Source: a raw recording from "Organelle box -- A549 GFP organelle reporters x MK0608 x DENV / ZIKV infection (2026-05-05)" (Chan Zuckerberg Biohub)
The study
Live A549 human lung adenocarcinoma cells carrying one GFP organelle marker and one mCherry virus reporter are filmed with or without dengue or Zika virus, and with MK0608 (an inhibitor of viral genome replication) or its solvent DMSO.

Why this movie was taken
It is one of 16 fields from well G2, the uninfected DMSO control, for comparison with uninfected MK0608 (G3) and Zika plus DMSO (G4). Top left: GFP-G3BP1, a stress granule marker, as a maximum projection that may not span the whole cell depth. Top right: label-free phase, one plane. Bottom left: mCherry pAL17, a Zika translocation sensor; from general knowledge, such sensors sit in the endoplasmic reticulum and enter the nucleus once cut by the viral protease. Bottom right: merge, GFP green, mCherry magenta. Spinning-disk confocal, 0.353 µm per pixel, gamma 0.7; the brightest parts can saturate. Only 4 frames, at 0, 6, 12 and 18 h after the first, so cells may move, divide or detach unseen. No correction for bleaching, drift or focus. Fields of one well may overlap and are not independent replicates.

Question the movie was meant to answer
Without virus or drug, how are G3BP1 and the sensor distributed in the cells, and does either distribution, or the cell layer, change over 18 h?

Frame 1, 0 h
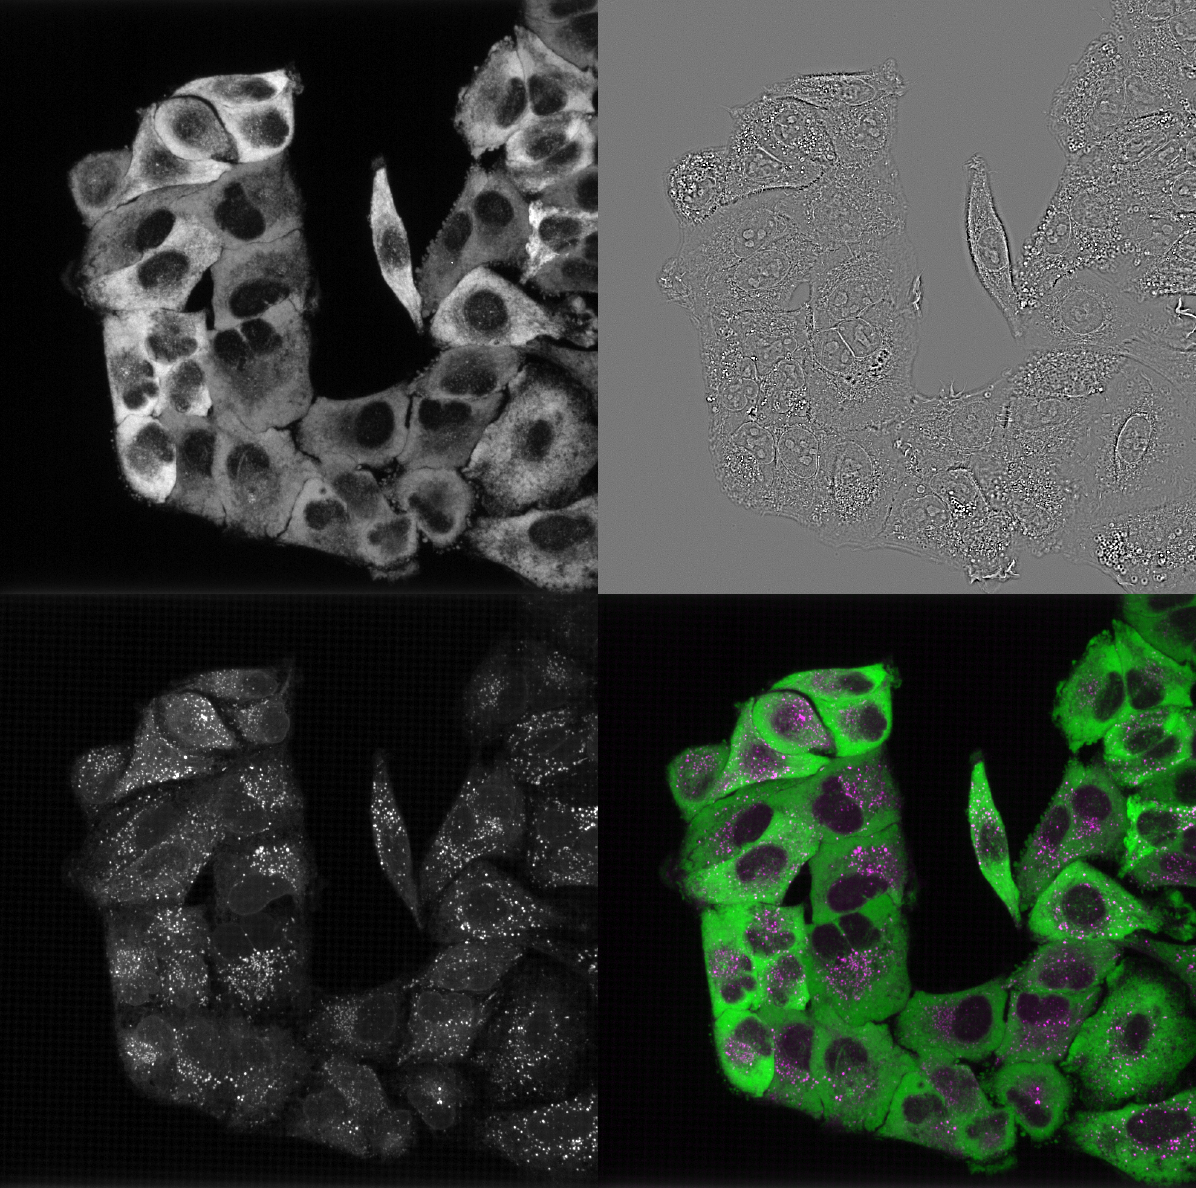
These A549 lung carcinoma cells form a subconfluent epithelial sheet around cell-free space, and with neither virus nor drug they define the resting state of both reporters. G3BP1 is an RNA-binding protein that normally stays dispersed in the cytoplasm. When stress stalls translation and frees mRNA from ribosomes, it condenses with that RNA into stress granules. Here GFP-G3BP1 fills the cytoplasm smoothly and is largely kept out of the nuclei, with no obvious large granules, so the cells show no sign of a strong stress response. Its level differs severalfold between neighbours, probably through unequal expression and cell thickness.

The Zika sensor should stay anchored in the ER until the viral protease cuts it. It gives a faint cytoplasmic haze and, in some cells, a thin nuclear rim, as expected for ER continuous with the nuclear envelope. Its brightest signal, however, is in puncta, often clustered beside the nucleus. These may be lysosomes, where mCherry resists degradation, or sensor aggregates; no marker here separates the two. Nuclei remain dim, so there is no sign of cleavage.

Most cells are flat and joined to neighbours, some have lobed or paired nuclei, and one spindle-shaped cell lies in the gap. The later frames test whether this baseline holds as the sheet grows.

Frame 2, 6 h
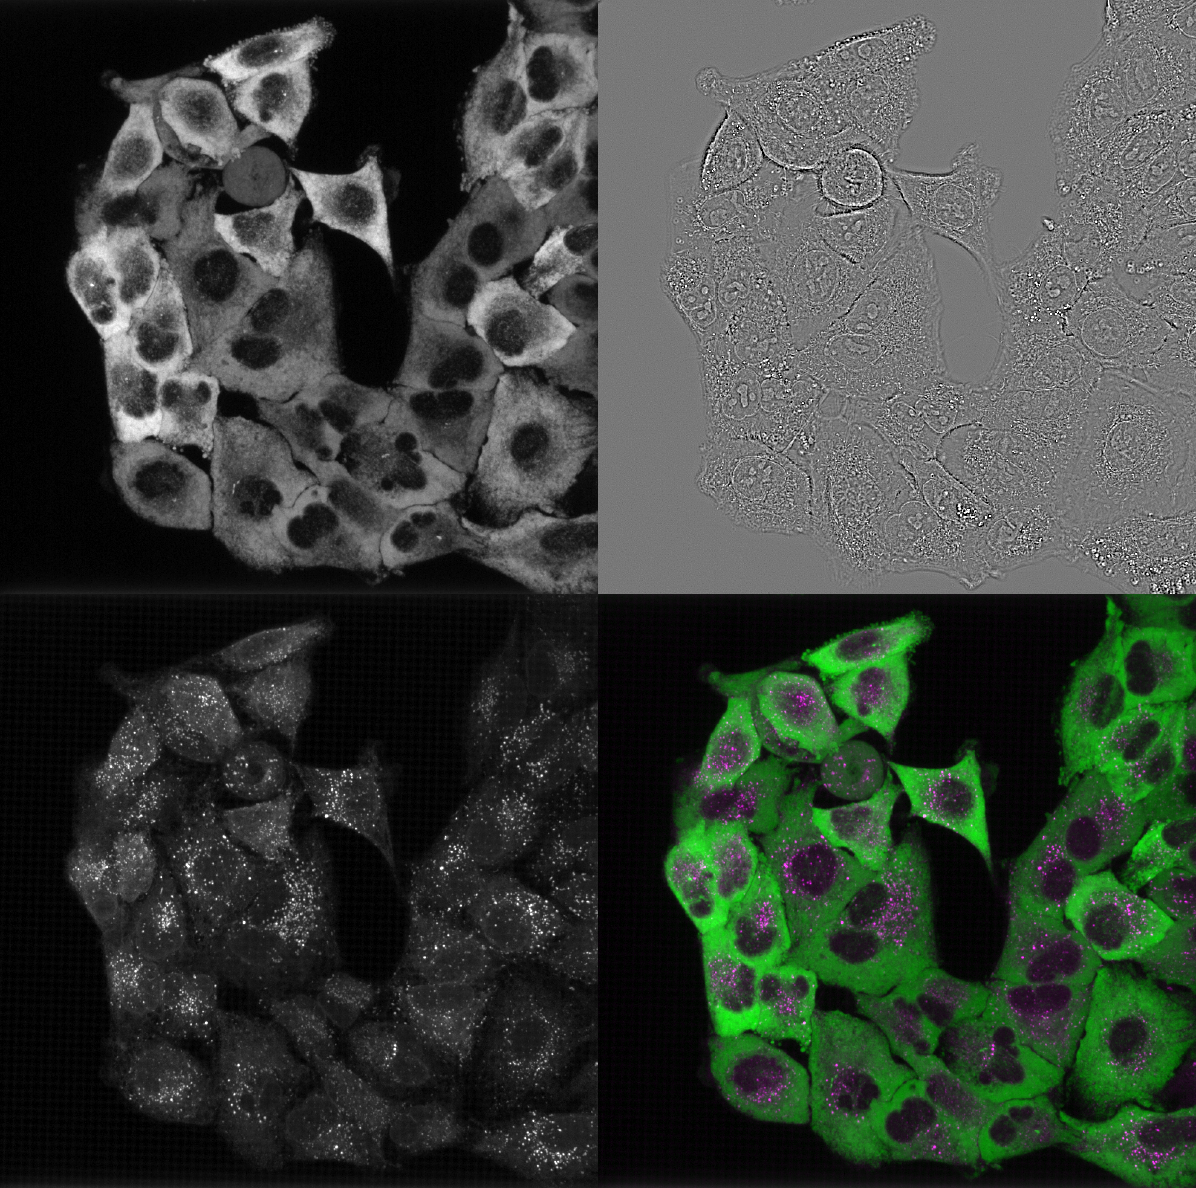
The sheet is remodelling and proliferating while both reporters keep their places in the cell. Cells on the two sides of the gap have spread and shifted, narrowing it, and a triangular cell now reaches across its upper part with a thin tail. It is probably the former spindle cell, re-spread and in contact with neighbours, though six unseen hours leave that uncertain.

One cell in the upper sheet has rounded up to about 22 µm, and phase shows a compact structure inside that is probably condensed chromosomes. It is most likely in mitosis: G3BP1 spreads almost evenly through it with no dark nucleus, as expected once the nuclear envelope breaks down. Sensor puncta lie around its centre. That loss of compartments is not viral cleavage.

In interphase cells G3BP1 remains smooth and cytoplasmic without clear stress granules, and nuclei are no brighter for sensor than the haze around them. The sensor puncta, however, have dimmed: they are about as numerous, but their total signal per cell area is about a quarter lower, while the haze is almost unchanged. A long-lived store could lose signal by photobleaching, dilution or slow degradation while new synthesis replenishes the ER pool; one step cannot separate these. One lower cell has several separate nuclear lobes, possibly from faulty chromosome segregation, but no division producing it was captured.

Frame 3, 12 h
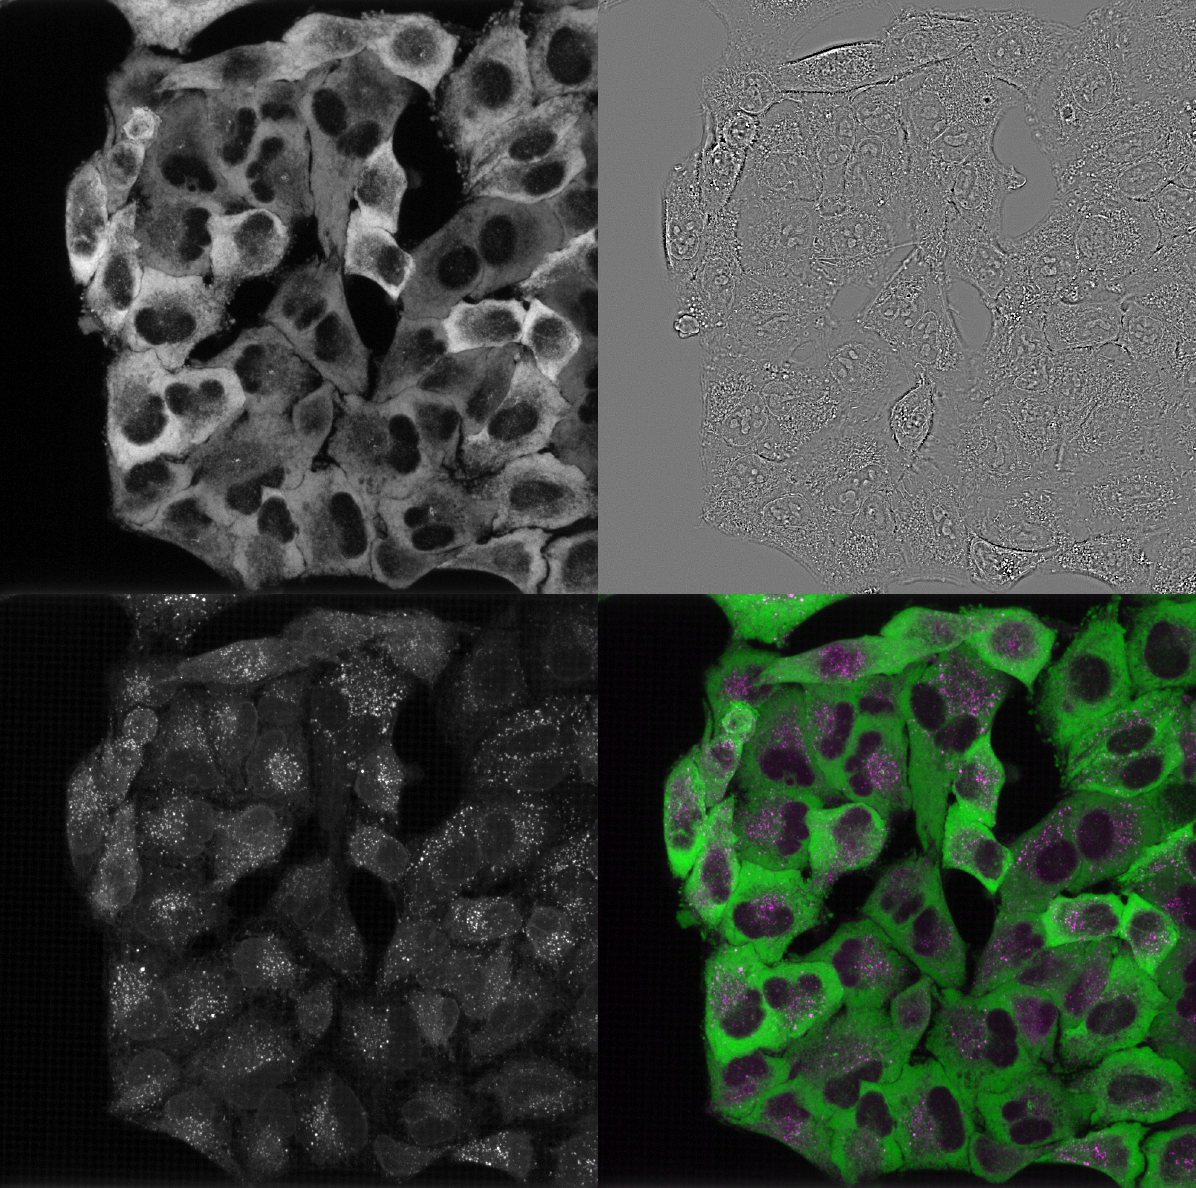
The sheet is filling its own gap, mostly by spreading and migration, with cell division probably contributing. Cells from the two sides now meet across most of the former inlet. What remains is one opening about 50 µm long in its upper part, a narrow cleft below and a few smaller holes. Another cell has entered at the top edge.

The single G3BP1-bright cell on the right side has given way to two similarly bright neighbours, probably its daughters, and two bright cells now sit near where the triangular cell was, perhaps daughters too. The rounded mitotic cell is gone. Two dim cells with lobed nuclei near its site could be its progeny, but six unseen hours prevent a lineage claim. A bright rounded cell at the left margin, only about 12 µm across, may be crowded out, newly divided or dying.

As cells pack closer, G3BP1 stays smooth and cytoplasmic without clear stress granules. Sensor remains in perinuclear puncta; faint haze and rims at some nuclei fit ER around them, with no strong nuclear accumulation to suggest cleavage. The puncta keep fading, to little more than half their 0 h signal per cell area, while the haze holds. The newcomer at the top edge carries puncta as bright as those at 0 h. Since it was outside this field before, that hints at photobleaching of a long-lived store in the filmed cells, though one cell may simply differ.

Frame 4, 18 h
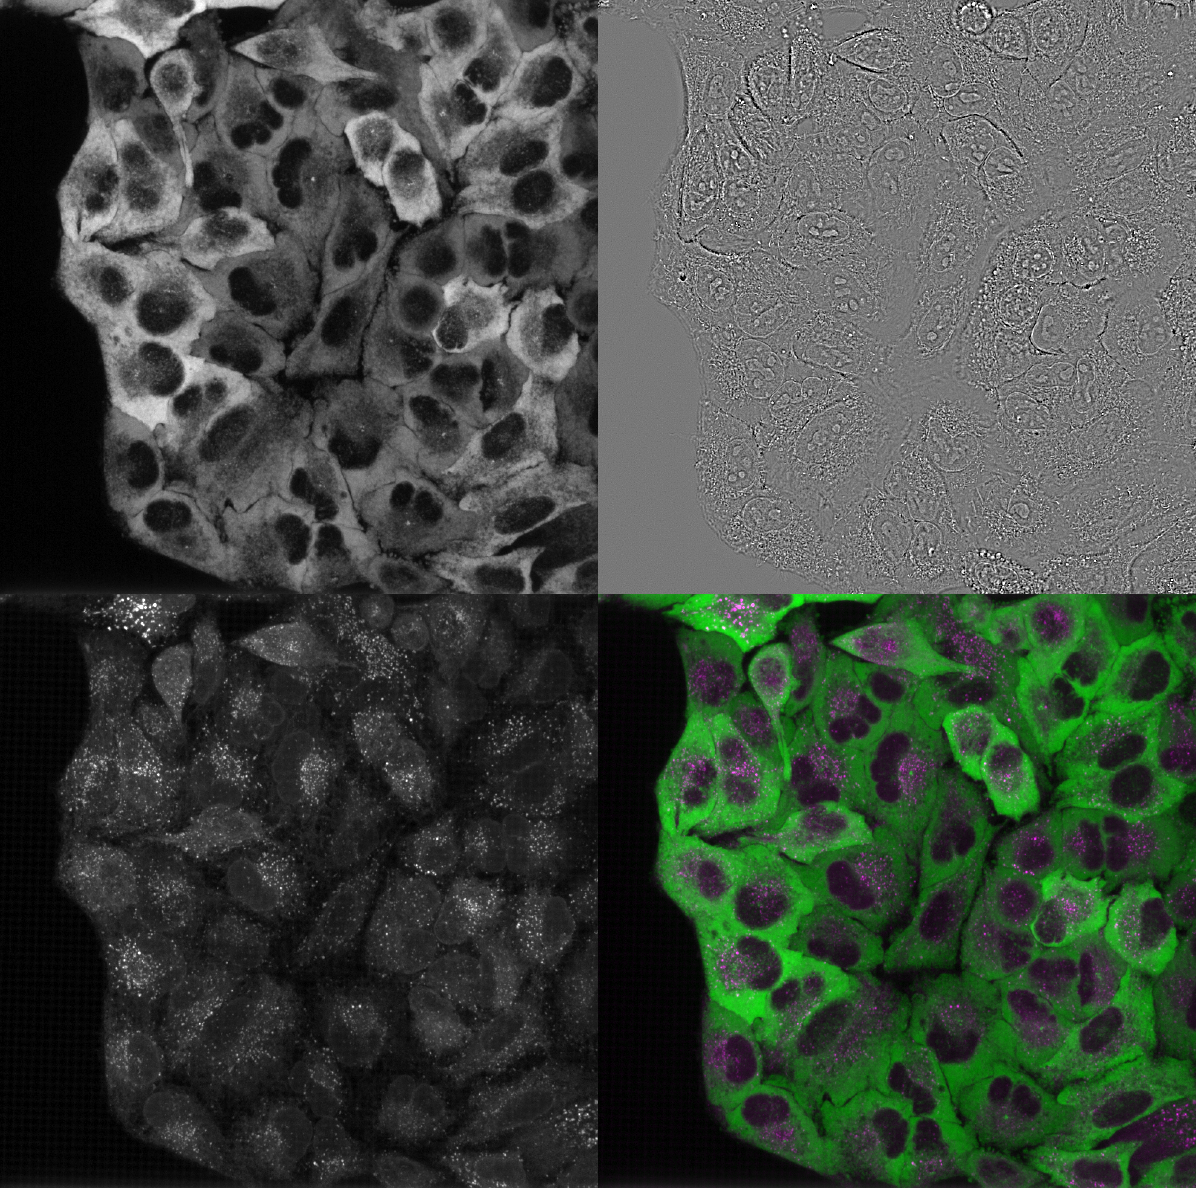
The sheet has closed its internal gap: the openings of 12 h are now thin seams and tiny gaps, with dim, spread cells filling the former gap. Migration and spreading probably did most of this, with division adding cells. The outer left margin advanced only a few micrometres along most of its length, so inward filling outpaced outward expansion there. At the top, the cells that entered from outside the field have joined the sheet.

Two G3BP1-bright cells now lie pressed together over the former gap, probably the pair that bordered it. The bright pair on the right also stays together, its members facing each other across a thin seam, so these likely sisters have remained neighbours as the layer packed around them. The small rounded cell at the left margin is no longer identifiable. A nearby teardrop cell trailing a long tail might be it re-spread, or a different migrating cell. Phase shows a new rounded cell at the top edge, about 13 µm across with a bubbly rim and no visible chromosome plate. It is more likely detaching or dying than in metaphase.

G3BP1 remains cytoplasmic; sparse tiny dots do not amount to a stress granule response. Sensor stays in perinuclear puncta and haze without clear nuclear accumulation. Over 18 h both reporters therefore kept their location, but not their full brightness. The puncta have lost a little over half their signal per cell area, the haze is unchanged or slightly higher, and median G3BP1 signal is nearly a fifth lower. The cell that came in at the top still has bright puncta, which again favours bleaching of an old store over a change in sensor behaviour, without proving it.

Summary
Uninfected, solvent-treated A549 cells migrate, spread and divide as an adhesive sheet while both reporters keep their resting locations. At 0 h the sheet surrounds a wide inlet containing one spindle-shaped cell. By 6 h the inlet has narrowed, a triangular cell bridges its upper part, and a rounded, probably mitotic cell has G3BP1 throughout, as expected after nuclear envelope breakdown. By 12 h cells meet across most of the gap, with one opening about 50 µm long left above a narrow cleft, and a G3BP1-bright pair stands where one bright cell stood, probably its daughters. By 18 h only seams and tiny openings remain and that pair is still side by side, while the outer left margin has moved little. Cells cover about 57% of the field at the start and 85% at the end, helped by cells entering from outside.

G3BP1 stays diffuse and cytoplasmic in interphase cells. It would be expected to condense with mRNA released from polysomes if stress stalled translation (PMC10824102), but no clear granule response appears. The sensor stays mainly in perinuclear puncta, with faint haze and nuclear rims consistent with ER retention. Its puncta dim steadily, losing a little over half their signal per cell area over 18 h, while the haze holds. Six-hour intervals hide the divisions and cell paths.

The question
The movie answers this partly: clearly for gross distribution and the layer, less so for subtle or brief changes. All four frames show smooth cytoplasmic G3BP1 with darker interphase nuclei, and sensor in puncta and haze, with nuclear sensor signal averaging 0.8 to 0.9 of the nearby haze throughout. The rounded cell at 6 h is a probable mitotic exception. Location is stable but brightness is not: sensor puncta fade and median G3BP1 signal falls by nearly a fifth. Both declines recur in other uninfected DMSO fields and an MK0608 field, so they belong to the unstressed baseline or its imaging and should not be credited to drug or virus. The layer changes substantially, its gap narrowing at 6 and 12 h and nearly closing by 18 h. In companion Zika-infected fields many nuclei become several times brighter than the haze and G3BP1 forms bright granules by 12 h, so both reporters can respond and their quiet here is informative. Transient granules between frames, or small ones outside the projected depth, could be missed. Faint nuclear sensor signal cannot be separated from overlying cytoplasm, and one field cannot establish well-wide behaviour or drug effects.

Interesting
1. Many nuclei are lobed, paired or fragmented in every frame, in both G3BP1-dim and G3BP1-bright cells. This could reflect failed cytokinesis or chromosome missegregation. The abnormal shapes are clear; the cause is uncertain, and no clear link to G3BP1 level appears. Live histone imaging every few minutes, with DNA-content measurement, would test it.

2. G3BP1 level differs severalfold between neighbours, and a bright cell appears replaced by a similarly bright pair by 12 h. Expression may be inherited, though bright cells are often compact, so thickness may contribute. I am moderately confident. Lineage tracking with a volume marker and sorted subclones would separate these, and arsenite could test whether level sets the granule threshold.

3. Sensor puncta often cluster on one side of the nucleus and fade while the haze persists. They could be aggregates, or lysosomes near the centrosome, since mCherry keeps fluorescing in lysosomes (PMC3931630). The clustering and fading are clear; identity and cause are unknown. A cell entering the field late still had bright puncta, which favours bleaching of a long-lived store over degradation or dilution, but it is one cell. LAMP1, ER and centrosome co-labelling would identify the puncta, and comparing with a sister field imaged only at 18 h would test bleaching.

